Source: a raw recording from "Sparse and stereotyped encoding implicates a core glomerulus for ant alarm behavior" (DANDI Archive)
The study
The authors image odour-evoked calcium signals in the antennal lobe, the brain's first smell centre, of living clonal raider ants (Ooceraea biroi). They use alarm pheromones, general odorants and a paraffin oil control to ask how alarm pheromones are represented across glomeruli, and how alike this is between individuals.

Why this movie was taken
It is one of many one-odour trials, from the unilateral alarm pheromone series, not chosen for what it shows. A worker 91-98 days into adulthood received 12% 4-methyl-3-heptanol, an alarm pheromone, from 2.3 to 7.3 s. GCaMP6s in olfactory sensory neuron axons brightens as calcium rises. Right antennal lobe; up is lateral, right anterior (the picture may be rotated or mirrored). Two-photon, 40 volumes about 1.2 s apart, 0-47.18 s; 0.385 µm per pixel. Left: fluorescence, dim planes brightened. Right: largest dF/F among planes against the first two volumes, black 0% or less, white +150%; falls are not shown. Both project 8 of 33 planes (35-140 µm deep), so depth is lost. Sideways shifts were corrected, but depth drift and bleaching were not; movement or drift can cause speckle, patches or bright edges at right.

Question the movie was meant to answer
Does fluorescence in the antennal lobe change around the odour pulse, and if so where, when and for how long, as distinct from movement or drift?

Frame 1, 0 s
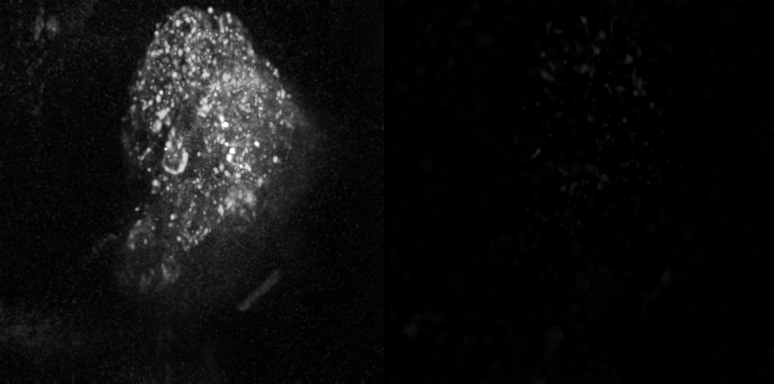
The antennal lobe is the ant's first smell centre, and here it is waiting for odour. Olfactory sensory neurons in the antenna send axons into it, where axons carrying the same receptor generally converge on one glomerulus and synapse onto projection neurons and local interneurons. Ants have an expanded receptor family and, in this species, roughly 500 glomeruli, so an odour's identity can be carried by which glomeruli become active. Only the sensory axons carry GCaMP6s, so the movie reports input to the lobe: spikes open presynaptic calcium channels, and the terminals brighten. The 4-methyl-3-heptanol pulse, starting at 2.3 s, will test whether this alarm pheromone recruits a few glomeruli or many.

At rest, the sensory axons already fluoresce enough to outline the lobe, with dense bright puncta and a small hook-shaped profile in its interior. The puncta are probably axonal swellings or indicator-rich aggregates; brightness here reflects indicator amount as well as calcium, so it does not mark active glomeruli. The dF/F map shows only faint, scattered specks and no glomerulus-sized patch. Because this volume is half of its own baseline, near-zero change is expected, and the specks most likely reflect noise or slight movement between the first two volumes.

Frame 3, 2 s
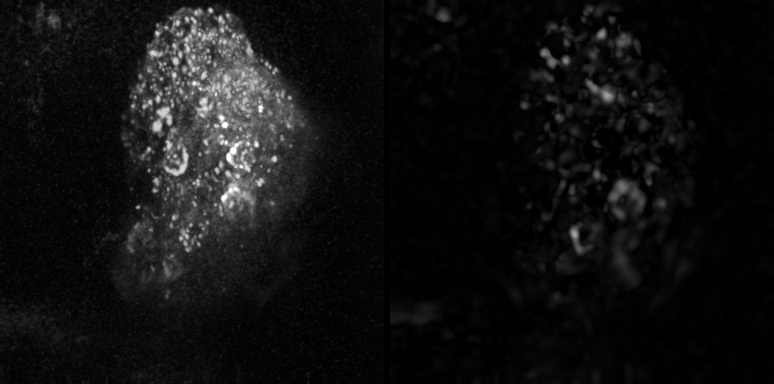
The ant's brain has probably shifted in depth just as the odour begins, so the lobe's first large change cannot yet be read as alarm-pheromone input. Between 1 and 2 s the rod-like structure outside the lobe almost vanishes, many puncta are replaced, and curved profiles become more complete. The dF/F map fills with mixed bright and dark speckle, including patches outside the lobe, where sensory axons should not respond. Tissue moving through the focal planes explains this combination better than calcium entry.

One glomerulus-sized ring and a smaller curved patch brighten in the lower lobe. Such rims fit sensory terminals concentrated in the outer shell of a glomerulus, as known in other Hymenoptera, and the hook noted earlier is probably part of one. This volume falls very close to 2.3 s, so an early response is possible, but drift could equally bring a rim into view. Sustained brightening of whole glomeruli would favour odour-driven input.

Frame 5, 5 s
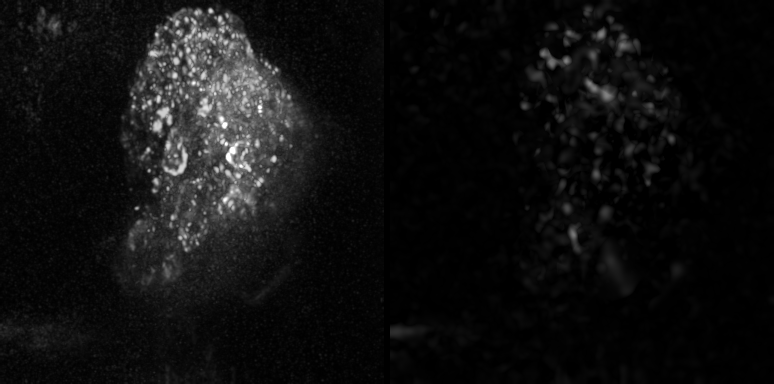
One glomerulus gives the first candidate for alarm-pheromone input, but it is brief and does not brighten alone. Its ring strengthens from 2 to 4 s, to about 50% dF/F, while the speckle and the neighbouring curved patch hardly change. Calcium entering one set of sensory terminals could do this shortly after odour onset. However, haze between the ring and the lobe's outer margin strengthens with it, which movement explains more easily than input to a single glomerulus.

By 5 s the ring and this haze have both gone from the dF/F map, and the bright rim has faded to puncta, although odour should continue until 7.3 s. Receptor adaptation or presynaptic inhibition could reduce input during a pulse, but so complete a loss in one volume is fast for GCaMP6s. The rod outside the lobe also faintly reappears and nearby profiles change shape, so movement probably contributes. No other glomerulus shows a comparably clear rise; whether this one recovers during the pulse will be informative.

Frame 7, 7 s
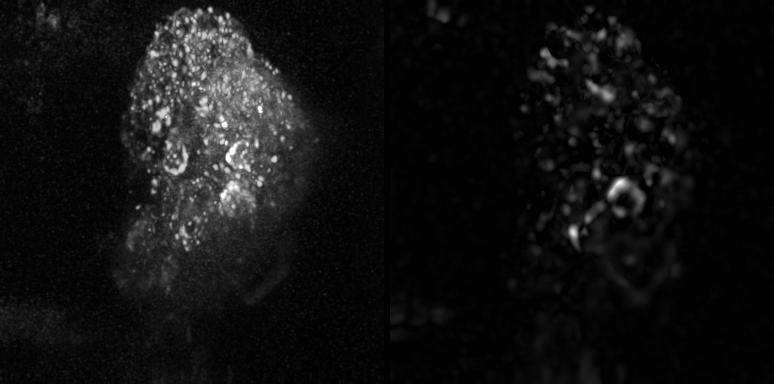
A patch near the lobe's edge, beside the candidate glomerulus, brightens late in the pulse and looks more like alarm-pheromone input than the ring does. It stayed below 5% dF/F from 2 to 6 s, whether the ring was present or absent, then rises to nearly 30% within one volume at 7 s. A spot at the lobe's upper tip and a broad, dim patch below the lobe begin to brighten with it. Calcium entering a few sets of sensory terminals would do this, although a start 4 to 5 s into the pulse is late; slow odour delivery or receptor recruitment may contribute.

The candidate glomerulus is still dark at 6 s, then reappears as a strong, hollow ring with a brighter cap of axon terminals. Meanwhile the rod outside the lobe, clearest at 6 s, dims and broadens, and faint V-shaped edges appear around it, where sensory axons should not respond. The ring was also bright when the rod had almost vanished at 2 s, and was lost when the rod returned, so the two seem to alternate and movement probably brings the ring into view. The smaller curved patch also strengthens.

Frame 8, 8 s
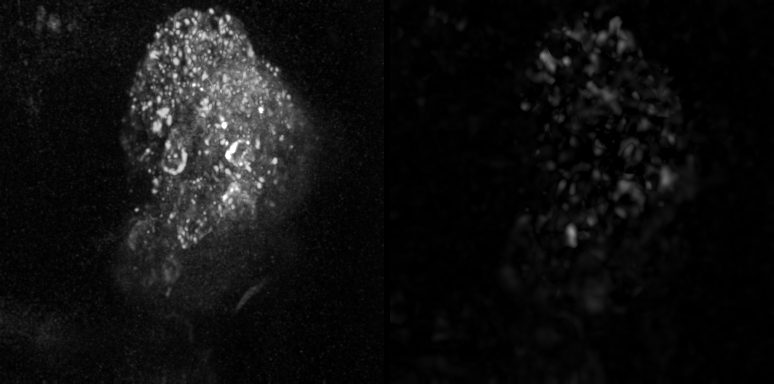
The patch near the lobe's edge keeps brightening just after the alarm pheromone ends while the candidate glomerulus fades, so the two probably report different things. Between 7 and 8 s the edge patch rises from nearly 30% to about 40% dF/F, and its terminals brighten in the fluorescence while the tissue around them does not. The upper-tip spot and the dim patch below the lobe strengthen too. Movement explains this poorly, because the lobe's arrangement changes in this step yet these sites continue the same rise. In a repeat trial of this ant with the same odour, these three sites also brightened between about 6 and 9 s, which makes sensory input the likelier cause.

The candidate glomerulus weakens to a faint, broken arc, and its bright cap of terminals breaks into puncta. Less receptor drive after 7.3 s could contribute, but the rod outside the lobe sharpens as the ring fades, and the ring also vanished at 5 s during odour, so tissue moving in depth remains likelier there. The smaller curved patch persists as a compact spot. Only a few sites brighten, with no broad recruitment of glomeruli.

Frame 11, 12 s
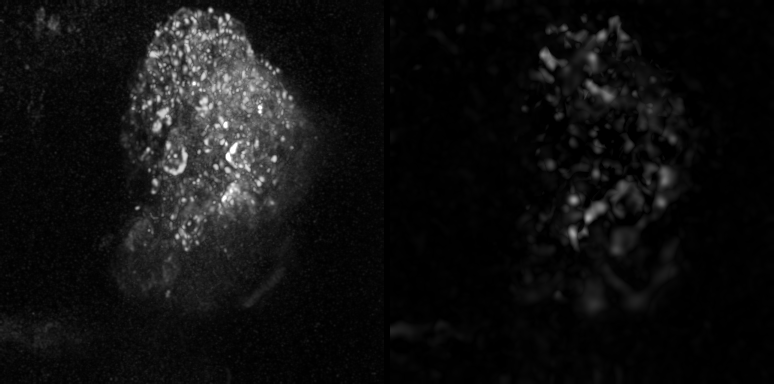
The candidate glomerulus brightens again without odour, which makes its ring poor evidence for alarm-pheromone input. The ring is essentially gone at 10 and 11 s, then returns as a dim, broken outline at 12 s, almost 5 s after the pulse. Calcium left from the odour should decline steadily rather than vanish and recover. At 12 s, elongated patches beside the ring brighten together with V-shaped edges around the rod outside the lobe, so tissue has probably moved in depth again.

The alternation I described is looser than I suggested: at 10 s the rod is already dim and broad, yet the ring is missing. Different depths may be displaced unequally, since planes are scanned in sequence.

The patch near the lobe's edge behaves differently, holding 35-45% dF/F throughout while the upper-tip spot and the dim patch below the lobe also stay bright. At 11 s the rod is sharp and the ring absent, much as at 6 s, yet the edge patch is many times brighter than it was then. Calcium in its sensory terminals therefore explains it better than depth. The compact lower spot also persists, but it was already bright at 2 s and lacks this timing.

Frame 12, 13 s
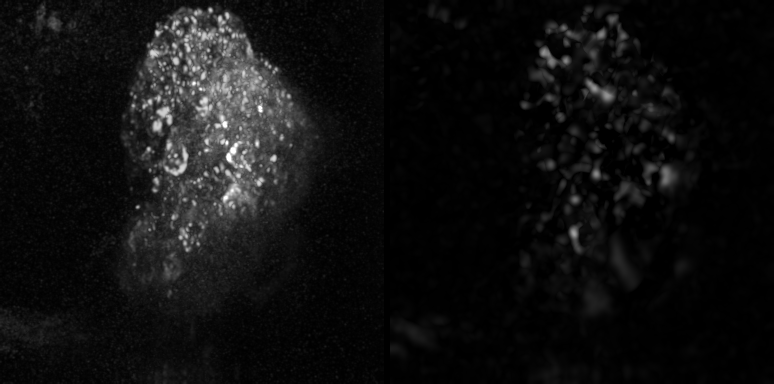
The lobe shifts in depth again, yet the few sites that brightened around odour offset keep their signal. Within one volume the candidate glomerulus loses its broken outline, leaving a chevron-shaped fragment, and the elongated patches beside it disappear. At the same time the rod outside the lobe almost vanishes, the V-shaped edges give way to one broad oblique band, and rounded profiles in the lower lobe lose their outlines. Calcium clearance from axon terminals would not rearrange structures outside the lobe.

The rod was also nearly absent at 2 s, but then the ring was bright, so the alternation I proposed does not hold as a rule; tilt or unequal displacement across depths probably fits better.

The patch near the lobe's edge reaches about 50% dF/F, 6 s after odour, its highest level so far, and the upper-tip spot and dim patch below the lobe remain bright. Sensory firing that outlasts the pulse could sustain them. The compact lower spot also outlasts this shift, but it brightened with the first movement, so lingering calcium is a weaker explanation for it.

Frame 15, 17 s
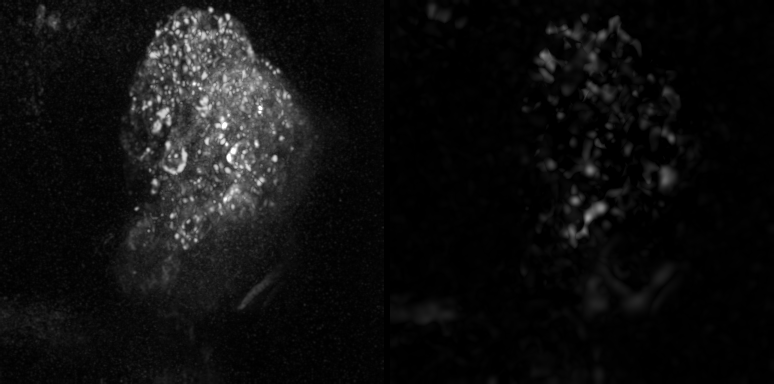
The lobe holds a fairly stable position for about 3 s, then shifts again, while the sites that brightened around odour offset stay bright. From 13 to 16 s most bright patches keep their places, while the candidate glomerulus loses its last chevron-shaped fragment by 15 s and does not recover.

At 17 s, within one volume, the rod outside the lobe returns, the V-shaped edges re-form and a bright patch in the upper lobe dims sharply. The compact lower spot, which had extended into a hook, breaks up as an elongated patch brightens beside it and the nearby puncta close into a rounder outline. Axon terminals could fire spontaneously, but opposite changes alongside rearrangement outside the lobe fit a different depth of tissue entering the sampled planes. The lower spot therefore follows position more than lingering calcium.

The patch near the lobe's edge keeps about 40% dF/F through this shift, almost 10 s after odour, whereas the upper-lobe patch falls by half. That stability fits sustained calcium in its sensory terminals better than a depth offset, which should change as the tissue moves.

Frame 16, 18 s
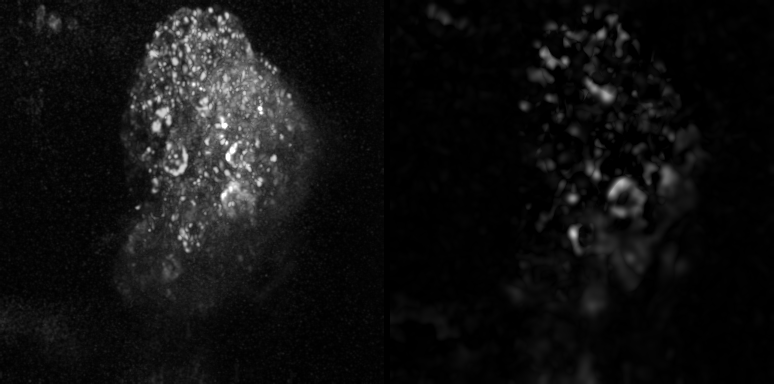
The candidate glomerulus regains a nearly complete ring almost 11 s after the alarm pheromone stopped, so its similar ring during odour probably reflects its position more than sensory input. Within one volume the hollow rim and bright cap of axon terminals return, much as at 7 s. The rod outside the lobe vanishes, the lower spot re-forms as a hook, and the elongated patch seen at 17 s disappears.

Ring, lower curved patch and missing rod also appeared together at 2 s, which suggests the brain has returned to a similar depth. I dismissed that link too fully at 13 s: the rod can be lost without the ring, but the whole combination does recur. Muscle contraction or haemolymph pumping may move the brain this way.

A spontaneous burst in these axons remains possible, but would not remove the rod or the neighbouring patch. The recurring arrangement also tests the patch near the lobe's edge: it is now about 50% dF/F, against less than 5% in this same arrangement at 2-4 s. Its brightening between those moments therefore needs more than a return of depth, and prolonged sensory input fits.

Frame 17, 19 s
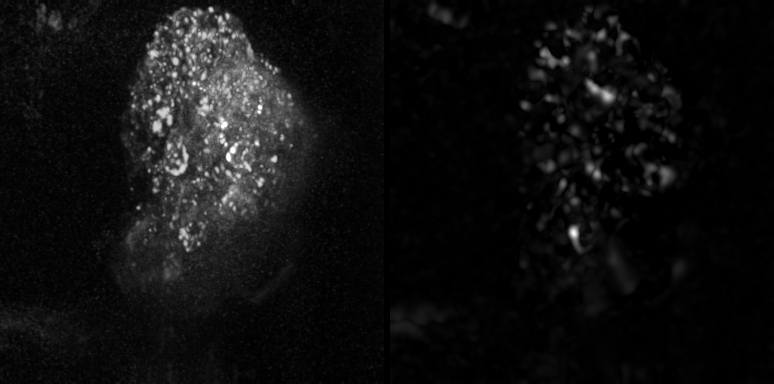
The lobe probably slips back toward an earlier position, and the candidate glomerulus again loses its whole ring within one volume. Its cap of axon terminals breaks into puncta while the haze across the lower lobe clears. GCaMP6s in other neurons usually takes longer than one such interval to lose a strong signal completely, so a fall in sensory firing alone is an unlikely cause. The rod outside the lobe faintly returns beside a broad oblique band. With the ring missing and the lower spot drawn into a hook, this resembles the arrangement from 13 to 16 s, as if the brain revisits a few positions.

The hook brightens slightly as the ring disappears, so the combination I proposed at 18 s is not a fixed unit. Its one-sided crescent beside a dark interior fits a displaced glomerular rim, although local axon firing cannot be excluded. The diffuse patch near the lobe's edge barely changes, almost 12 s after odour.

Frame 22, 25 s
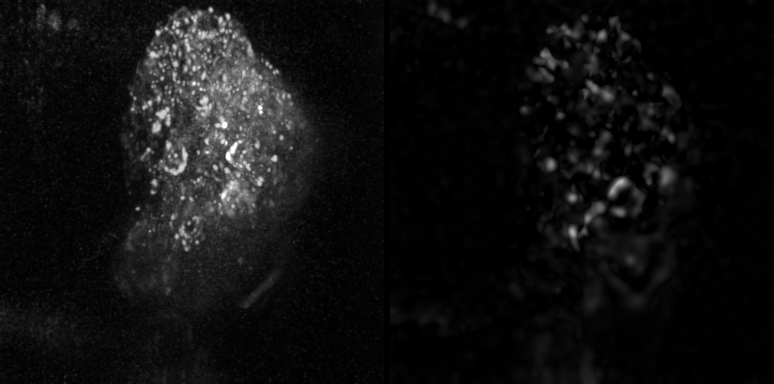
The candidate glomerulus brightens twice more without odour, so its ring still does not report a response to the alarm pheromone. It returns faintly at 21 and 22 s, is lost at 23 s, then forms a strong, broken ring at 25 s, about 18 s after the pulse. Calcium left from the odour would not rebuild this way. Spontaneous firing of its sensory axons could, but the second return follows a shift of the whole brain: at 24 s the rod outside the lobe sharpens while the hook and the upper-lobe patch dim. By 25 s the V-shaped edges and the elongated patch near the hook are back, much as at 17 s.

The ring now coexists with a sharp rod, so the missing rod is not part of the ring's recurring position as I suggested at 18 s. Different depths probably move unequally, or at different moments of the sequential scan. The patch near the lobe's edge holds about 45% dF/F through all of these shifts, again favouring sustained calcium in its terminals.

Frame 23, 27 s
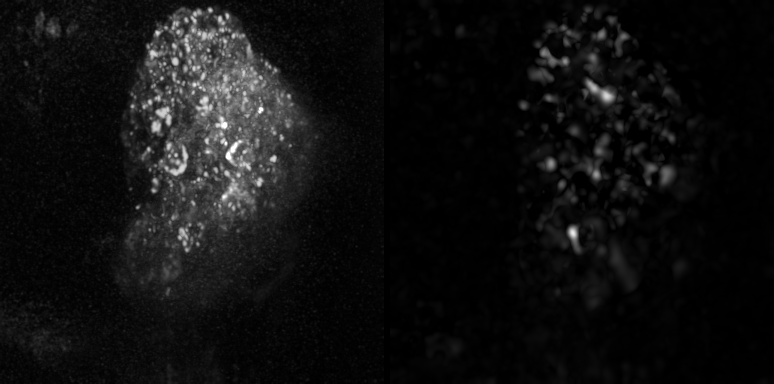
The lobe probably slips back to the position it held from 13 to 16 s and revisited at 19 s, with no sign of new sensory input. Within one volume the candidate glomerulus loses its whole ring, the rod outside the lobe almost vanishes, and the V-shaped edges give way to one broad oblique band. The elongated patch beside the lower spot disappears, while that spot extends into a bright hook and the upper-lobe patch strengthens.

Opposite changes in neighbouring terminals could in principle reflect axons falling silent as others fire. However, this same set has now recurred, always with the rod lost, which fits a recurring tissue position better. In the fluorescence, the two curved rims in the middle of the lobe hardly change as the puncta around the hook rearrange, supporting unequal displacement across depths.

The patch near the lobe's edge persists about 19 s after odour at over 40% dF/F, longer than calcium from a brief pulse would usually last. If it is odour-driven, its axons probably keep firing after the pulse, perhaps because odour or receptor activation lingers.

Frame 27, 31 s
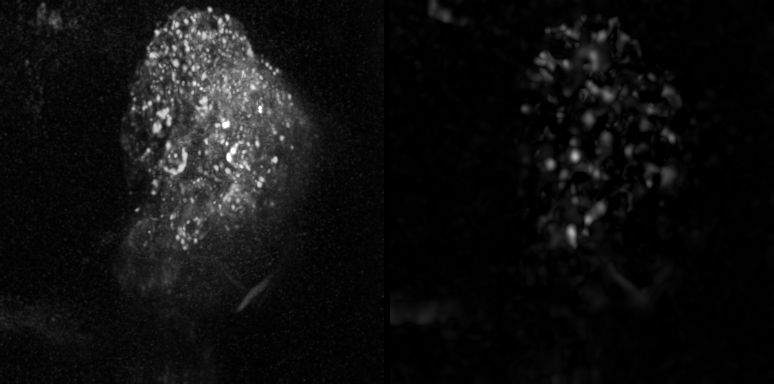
The brain keeps shifting between a few positions, and the antennal lobe shows no new sensory input. The candidate glomerulus brightens for just one volume, at 29 s, as an arch around an inner spot, and is gone at 30 s. This is almost 22 s after the alarm pheromone ended, and the upper-lobe patch dims as the arch appears. At 30 s the upper-lobe patch, the hook and the oblique band outside the lobe return much as at 27 s. By 31 s the rod has sharpened, V-shaped edges have formed and an elongated patch lies beside the shortened hook, much as at 17 s.

Spontaneous axon firing could brighten the glomerulus, but would not restore these arrangements outside the lobe. At 28 s the rod returns while the hook and upper-lobe patch stay bright, so their link with a lost rod is looser than I suggested at 27 s; depths probably shift partly independently.

The patch near the lobe's edge shows a first hint of decay, falling to about 30% dF/F by 31 s from a long plateau near 45%. The dim patch below the lobe has roughly halved since its peak, as fading sensory calcium would produce.

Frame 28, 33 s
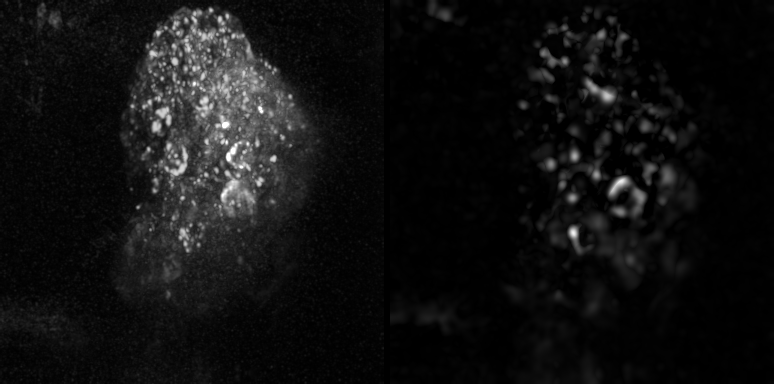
The brain probably returns to the position it held at 18 s, bringing the candidate glomerulus back as a strong ring more than 25 s after the alarm pheromone ended. Within one volume, its hollow rim and bright cap of axon terminals reappear, the lower spot extends into a hook and haze spreads across the lower lobe. The rod outside the lobe, its V-shaped edges and the elongated patch beside the hook vanish together. Spontaneous firing of sensory axons could brighten a ring, but would not remove the rod.

This combination has now recurred, so the lost rod does accompany one of the ring's positions, though not all, which I ruled out too firmly at 25 s. Since 7 s the ring has returned every 4 to 6 s, perhaps reflecting repeated muscle contraction or haemolymph pumping; a faster rhythm sampled only every 1.2 s could look similar. The patch near the lobe's edge recovers to about 45% dF/F in the same step, so movement does modulate it, even though its onset late in the pulse fits sensory input.

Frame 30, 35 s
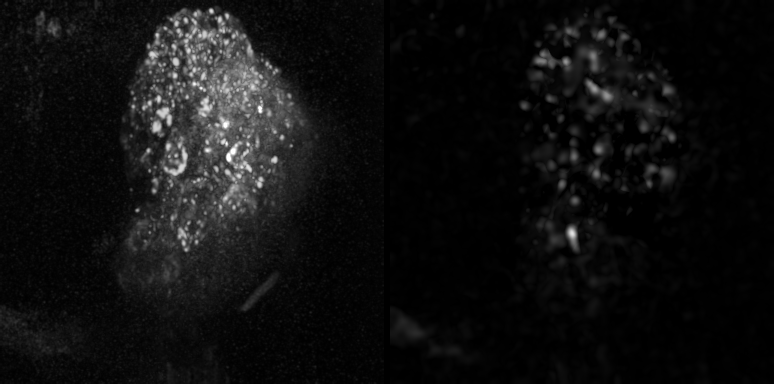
The lower part of the lobe probably moves partway back toward its starting position, taking the candidate glomerulus's signal away with no sign of new sensory input. Its ring fades in two steps, to a faint, broken outline at 34 s and then nothing at 35 s. That staged loss could resemble calcium being cleared from axon terminals, but at 34 s the elongated patch beside the hook and faint edges around a blurred rod appear as the ring dims. By 35 s the rod is sharp, as it was before odour, and those edges, the patch and the lower-lobe haze have nearly gone.

The upper lobe does not reset in the same way: speckle persists, its bright patch weakens and a faint haze appears around it. The lower spot stays bright, so displacement is probably uneven across the lobe. The patch near the lobe's edge falls to about 30% dF/F but remains far above its level at 6 s, when the rod was also sharp and the ring absent. Movement dims it, then, without explaining all of it, and unusually prolonged sensory calcium remains the better account.

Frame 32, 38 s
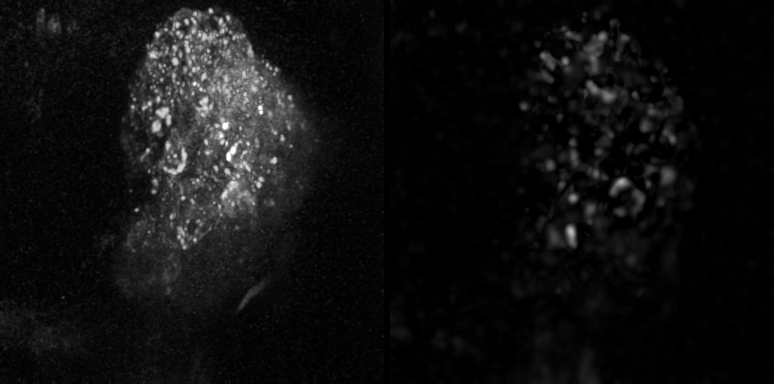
The candidate glomerulus brightens again about 30 s after the alarm pheromone ended, probably because its shell of axon terminals moves back into the sampled planes. It builds over two volumes: at 36 s a partial arch surrounds an inner spot, and by 38 s this has become a stronger, broken ring with a dark centre. A gradual rise could suggest spontaneous firing, but calcium entering the same terminals should brighten a fixed pattern. Going from arch and spot to hollow ring fits optical sections passing from the cap of a rounded shell toward its middle.

The rod outside the lobe blurs at 36 s, then returns thinner and bent, while the interior profile opens from a loop toward a hook. The upper-lobe patch strengthens as the arch forms, unlike at 29 s, so that link was not consistent. The patch then dims with the lower spot. The diffuse patch near the lobe's edge persists, and no other glomeruli join in.

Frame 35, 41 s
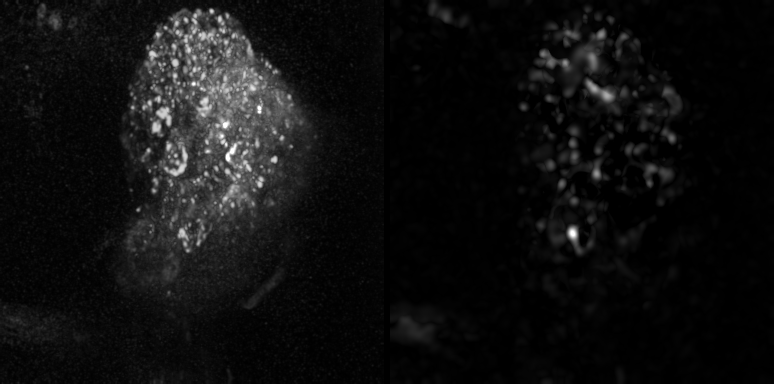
The candidate glomerulus loses its whole ring within one volume and stays dark through 41 s, so its rise at 38 s was as brief as most of the earlier ones. As the ring goes at 39 s, its hazy cap of axon terminals thins to puncta, and V-shaped edges form around the rod outside the lobe. Most upper-lobe patches meanwhile keep their places, so the displacement probably affects mainly the depths holding the lower lobe and rod.

The lower spot dims at 39 s, then strengthens over the next two volumes and by 41 s curves into a hook around a dark interior. Such a local climb could be spontaneous firing in a few sensory axons. However, nearby puncta open into a rounder profile as it brightens and the rod blurs, which better fits a glomerular rim sliding into the sampled planes. Patches well outside the lobe also appear at 39 s, fade at 40 s and return at 41 s, so movement continues.

The patch near the lobe's edge is now at about 25% dF/F, little more than half its plateau, and the upper-tip spot and dim patch below the lobe have nearly faded. This shared decline, more than 30 s after odour, fits slowly ending sensory input.

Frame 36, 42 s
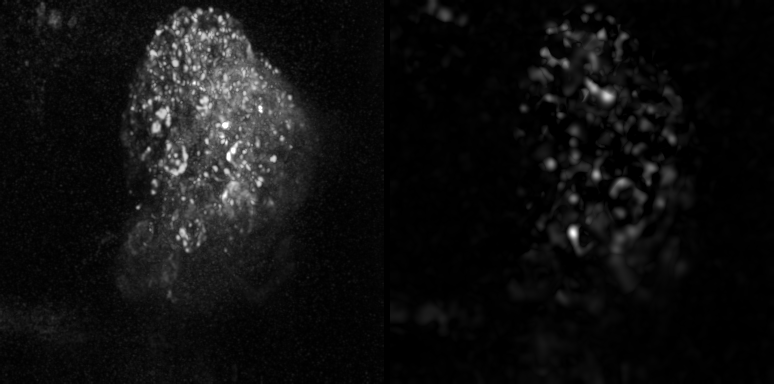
The candidate glomerulus brightens again almost 35 s after the alarm pheromone ended, most likely because tissue has moved once more rather than because its sensory axons received new input. Within one volume its upper rim returns as a broken arch around an inner spot, much as at 29 and 36 s. The rod outside the lobe vanishes in the same step, and haze spreads through the lower lobe, including an oblique band beyond the arch. Spontaneous firing could brighten the rim, but would not remove the rod.

The lost rod, haze and persisting hook recall 18 and 33 s, when the ring was nearly complete. The partial arch now suggests a similar position that cuts the glomerular shell nearer its cap.

The hook and the upper-lobe patch barely change, so the displacement is again uneven. The hook has stopped climbing, which leaves its earlier rise without any sign of a spreading or sustained response.

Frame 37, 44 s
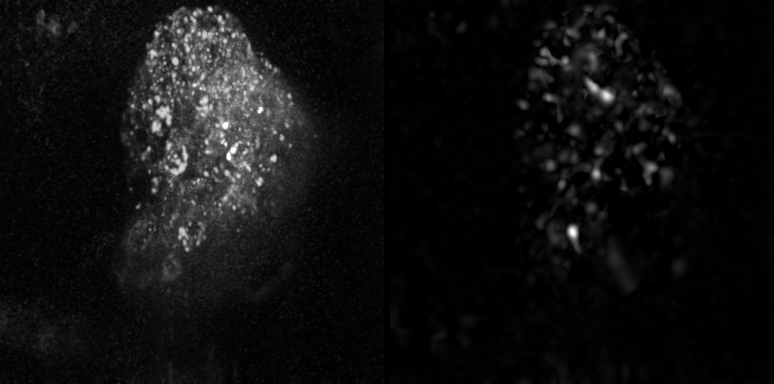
The candidate glomerulus goes dark again about 36 s after the alarm pheromone ended, probably because its axon terminals have slipped out of the sampled planes. Within one volume the arch and its inner spot disappear completely, and the haze and bright terminals around them thin out. A fall in spontaneous firing could dim the arch, but the rod outside the lobe also returns, faint and broad, beside an oblique band, while patches well outside the lobe fade. Ring lost, faint rod and oblique band together recall 19 s, so the brain has probably revisited that position.

The lower spot stays bright but loses the curved end of its hook, again as a rim partly leaving a plane would look. The upper-lobe patch and the diffuse patch near the lobe's edge hardly change, so the displacement still falls mainly on the lower lobe and its surroundings. No other glomerulus gains signal, leaving no sign of delayed odour input.

